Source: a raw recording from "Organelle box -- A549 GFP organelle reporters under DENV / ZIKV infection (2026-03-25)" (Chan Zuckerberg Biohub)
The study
Live human lung adenocarcinoma cells (A549), each well carrying one GFP-tagged marker (NPM1, H2BC21, ACTB, SLC3A2 or G3BP1), were imaged in 3D every 6 h on a spinning-disk confocal, in a dengue-infected, a Zika-infected and two uninfected control wells.

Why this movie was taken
It is one of 9 dengue fields (well C2) with the chromatin marker; the collection allows comparison with Zika (9 fields, well D2) and uninfected cells (16 fields, wells A2 and B2). Left: GFP-H2BC21, a chromatin marker, as a maximum projection that may not span the full cell depth, gamma 0.7, brightest parts possibly saturated. Right: label-free phase, one plane, reconstructed from brightfield. Scale 0.353 µm per pixel. There are only 4 frames, at 0, 6, 12 and 18 h after the first; filming began a few hours after virus was added, exact delay and dose not given. No channel shows which cells are infected. Cells may move, divide or detach unseen between frames. Bleaching, drift and focus are uncorrected. Fields of one well may overlap and are not independent replicates. The field was not chosen for what it shows.

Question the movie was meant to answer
Do the nuclei, their chromatin, or the number and shape of cells change over 18 h in a dengue-exposed well, and does any change differ from uninfected wells?

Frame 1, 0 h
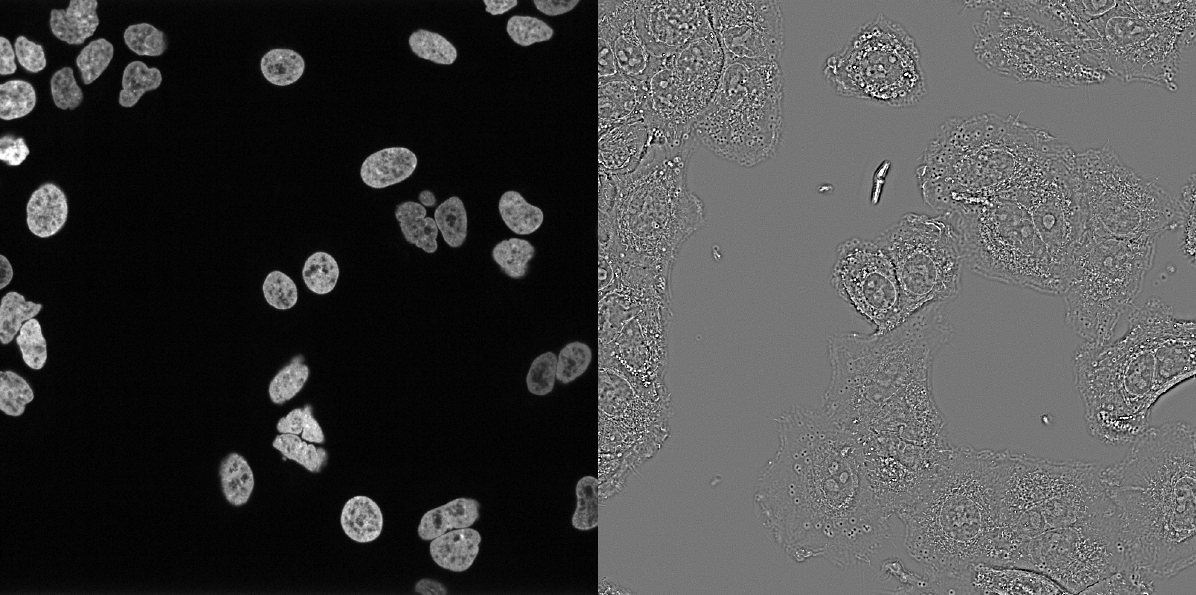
These A549 cells, a lung epithelial cancer line, grow as flat, adherent islands and package their DNA around histones. GFP-H2BC21 is a tagged H2B histone, so its signal reports where chromatin lies and how densely it is packed. Dengue is an RNA virus that copies itself in the cytoplasm on remodelled ER membranes. In other work its capsid protein also enters nuclei and binds histones, so chromatin could respond directly, or indirectly through stress, cell-cycle changes or death.

At this first time point, a few hours after virus was added, the population looks largely healthy. Most of the roughly three dozen nuclei are smooth ovals in interphase, with fine-textured chromatin, small dense foci and dark gaps where nucleoli probably exclude histone. In phase, the cells are spread, with thin lamellae at island edges, granular cytoplasm and open substrate left to grow into. Several nuclei are lobed or cleft, and a small separate chromatin body lies beside one pair; such irregularity is common in this aneuploid line and need not be viral. One compact, very bright nucleus at the field's left margin may be mitotic or dying. Without an infection marker, and this early in a viral cycle that takes about a day, this frame serves as a baseline.

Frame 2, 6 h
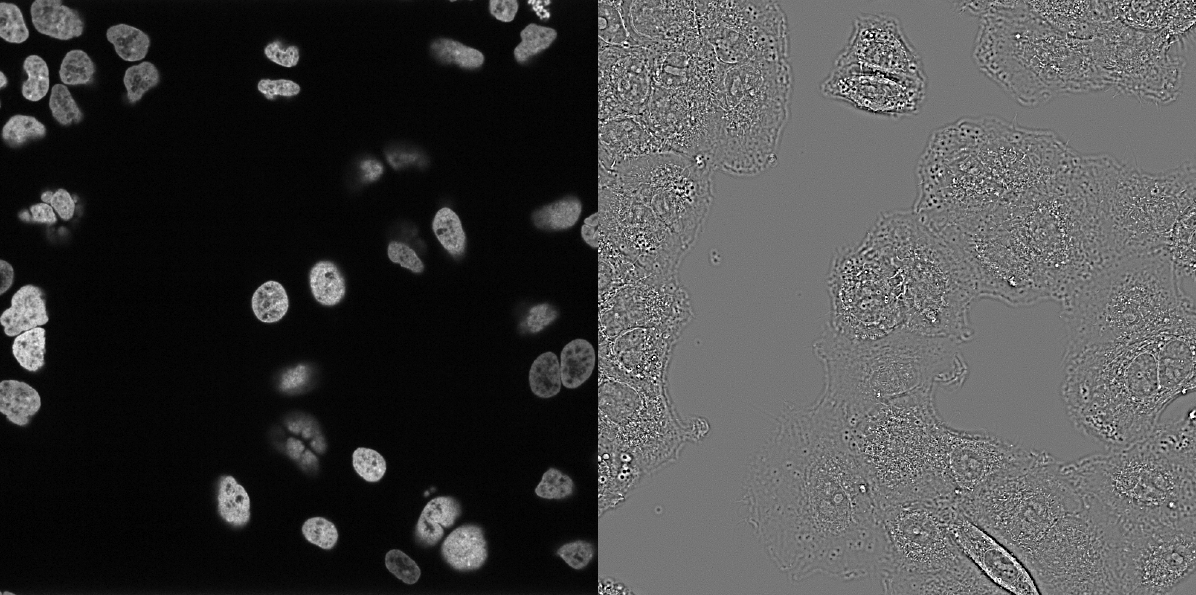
The population is still growing, so any virus present has not stopped the cell cycle across the field. The isolated cell near the top very probably divated between frames: its single oval nucleus is replaced by two small nuclei, each carrying roughly half its histone signal, in two cells sharing a straight border. The round nucleus low in the field has probably also given two smaller ones, and the large oval nucleus at the top of the central island is now two dim ones, probably another division. Most cells remain spread and attached, with no broad loss.

Some nuclei look abnormal. Near the left margin, where one large smooth nucleus lay, there are now two groups of lobes. In phase a border runs between them and both cells are spread, so this too is very probably a division, whose daughters have irregular nuclei, either still re-forming or after faulty segregation; apoptosis fits poorly. Low in the field an elongated nucleus now has a deep cleft, with two chromatin specks beside it. Grainy, intensely bright chromatin at the top right edge could be mitotic or dying. The dim, blurred nuclei in the centre probably lie outside the sharply imaged depth; that is not evidence of histone loss. Without infection status, none of this can be attributed to dengue.

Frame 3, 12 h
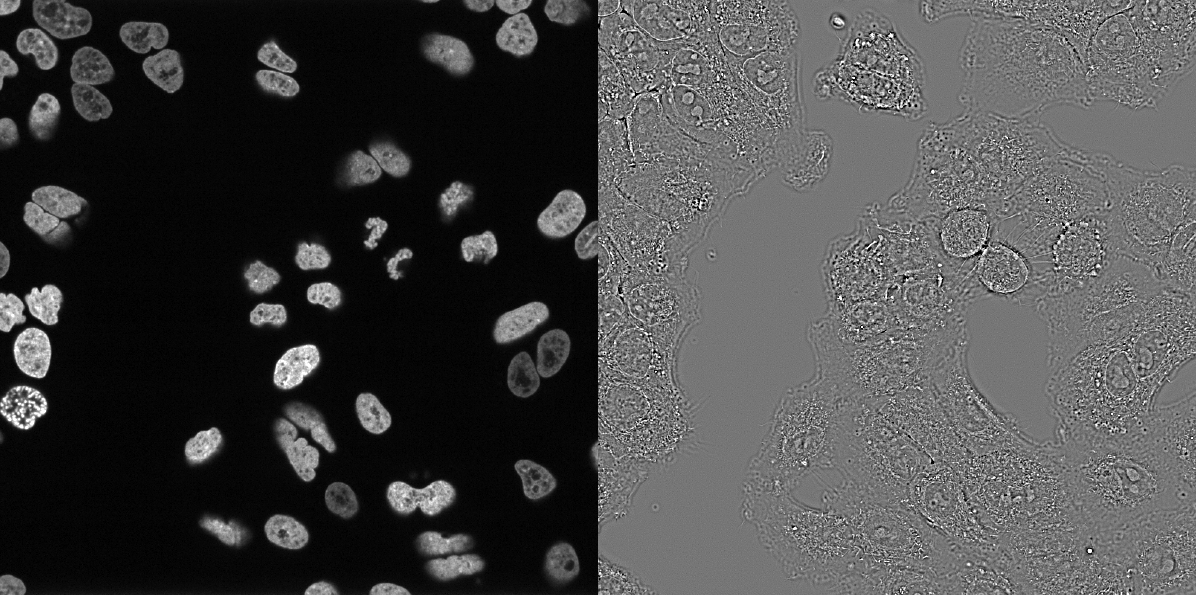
The population is dividing actively at about 12 h of filming, so any dengue present has not blocked mitosis field-wide. One cell is caught finishing division: two curved, condensed chromatin plates face each other inside two rounded daughters that still touch, which is telophase or early cytokinesis. Just beside them, two large round nuclei have given way to four small, crinkled ones, very probably two completed divisions whose daughter nuclei have yet to swell and smooth. On the other side of the telophase cell lie two more small, crinkled nuclei, one in a cell that is still rounded, probably a further recent division. A lobed left-edge nucleus and the round neighbour of the cleft nucleus have each probably given two as well. At the left edge, a formerly smooth nucleus has packed its chromatin into bright clumps within an oval outline; its cell remains spread, so prophase is likelier than apoptosis.

The lobed daughters near the left margin have swollen into larger, smoother, adjacent nuclei, so much of their earlier irregularity was probably nuclei still re-forming; the lower one is still divided into lobes. A dumbbell nucleus low in the field, probably the cleft one seen before, and persistently lobed neighbours suggest lasting shape defects, common in A549. No widespread chromatin collapse or detachment appears.

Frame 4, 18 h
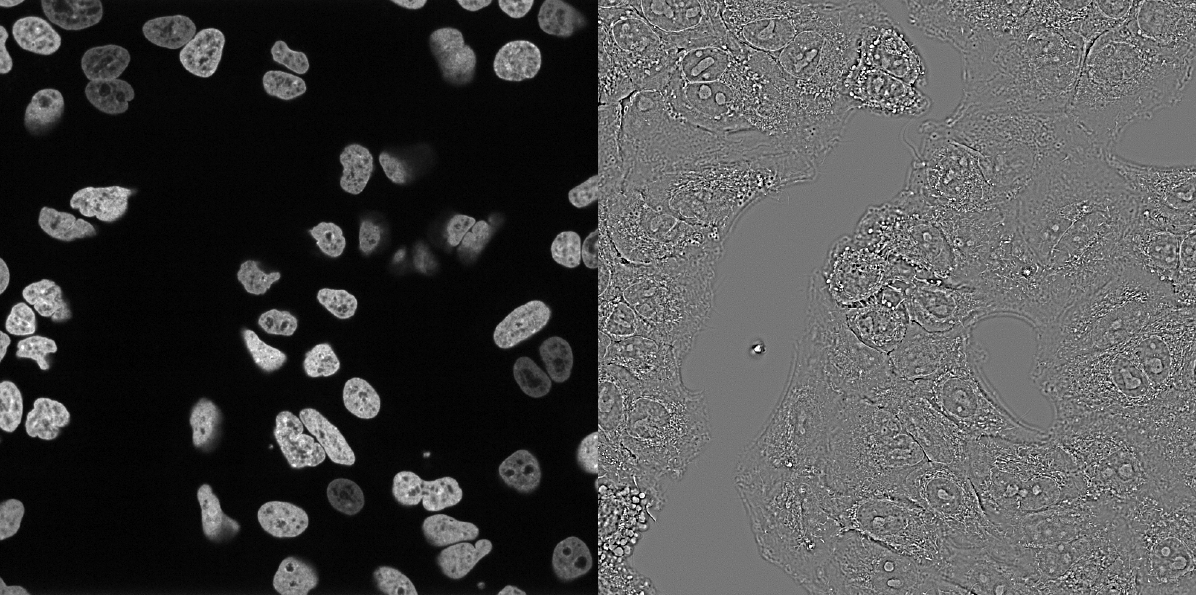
By 18 h the divisions caught earlier are over and no nucleus in the field is visibly in mitosis; the population is still growing and shows no field-wide damage. Three of the four crinkled daughters have smoothed, with clearer histone-poor gaps, as expected when chromatin decondenses and nucleoli re-form, while one keeps a ragged, tailed outline. They have swollen only modestly, by about 15% in area. The telophase pair has flattened back into the sheet; dim, blurred nuclei there are probably the daughters, lying partly outside the imaged depth. The large bright nucleus below the four has probably divided too, since two half-sized nuclei now share its signal, and so has a bright oval near the left margin. Beside it, two nuclei lie where the clumped one was, which fits prophase, although its daughters cannot be traced.

The isolated pair now touches the left island, which has spread toward it. Lobed and tailed nuclei, the dumbbell and a few chromatin specks, possibly micronuclei, suggest persistent shape or segregation defects, but lobed nuclei and specks also occur in uninfected wells. One bubbly cell at the lower left may be dying, but the chromatin beside it is not condensed. A similar bubbly cell in an uninfected field is there from the first frame and stays attached for 18 h, so this look is neither specific to dengue nor proof of death.

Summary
A549 cells grow as adherent islands, and H2BC21, a tagged H2B histone, shows how they pack and redistribute chromatin as they divide. Dengue copies itself in the cytoplasm, so any effect on nuclei would come through its capsid protein, which binds core histones in liver cells (PMC3164731), stress, cell-cycle changes or death. At 0 h most cells were spread and in interphase. By 6 h the isolated cell and a left-margin cell had very probably divided, the latter into daughters with lobed nuclei. At 12 h one cell was in telophase or early cytokinesis, two neighbours and probably others had just divided, and clumped chromatin at the left edge suggested prophase. By 18 h most crinkled daughters had smoothed and swollen a little, as expected when chromatin decondenses. Nuclei in the field rose from roughly 37 to about 64, probably mainly by division, with some migration into the field. The islands spread into open substrate and the isolated pair joined one. Lobed nuclei were present throughout, and no widespread chromatin collapse or detachment appeared.

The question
Partly answered. Within this dengue-exposed field, cell number rises about 1.7-fold, and individual nuclei condense, divide and re-form. Both fit ordinary proliferation. I see no clear difference from uninfected wells. Nuclear counts rose roughly 1.6- to 1.7-fold in three dengue fields and 1.7- to 2.1-fold in three uninfected fields, but the dengue fields began more crowded, migration is not excluded and fields of one well are not independent. At 18 h, median nuclear area (150 to 171 against 148 to 167 µm²), chromatin texture and the share of irregular outlines (14 to 25% against 12 to 26%) overlapped; automated outlines merge some touching nuclei. Looking normal does not mean uninfected: in other work A549 cells that were all infected showed no obvious change in form at 28 h (PMC3966871), and a stress response appeared at about 24 h (PMC2045667). Infected cells are unmarked here. A slower cycle, a modest rise in nuclear defects, or damage after 18 h could all have been missed.

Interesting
1. Two neighbouring cells, still undivided at 6 h, apparently gave four similarly crinkled nuclei by 12 h. They may be sisters sharing cell-cycle timing. The paired divisions are very probable; kinship is a guess. Imaging every 10 minutes with lineage tracking and a FUCCI reporter would test it.

2. An elongated nucleus low in the field was cleft by 6 h, with two chromatin specks beside it, and was probably the one that became a dumbbell by 12 h and stayed so at 18 h. It could reflect failed segregation, a weak lamina or squeezing by the cytoskeleton. The shape is clear, but its identity between frames and the specks' origin are uncertain, and lobed nuclei and specks also occur in uninfected wells. Lamin and DNA staining, with blinded scoring across all wells, would help.

3. A cell at the lower left is packed with bubble-like structures at 18 h, while a nucleus beside it keeps interphase-like chromatin. An uninfected field holds a similar cell from its first frame, and it stays attached for 18 h, so dengue is not needed to explain this. Vacuolation from stress, ordinary death or a cell that moved in are all possible. Viral envelope or dsRNA staining, an ER marker and a death dye would separate these.

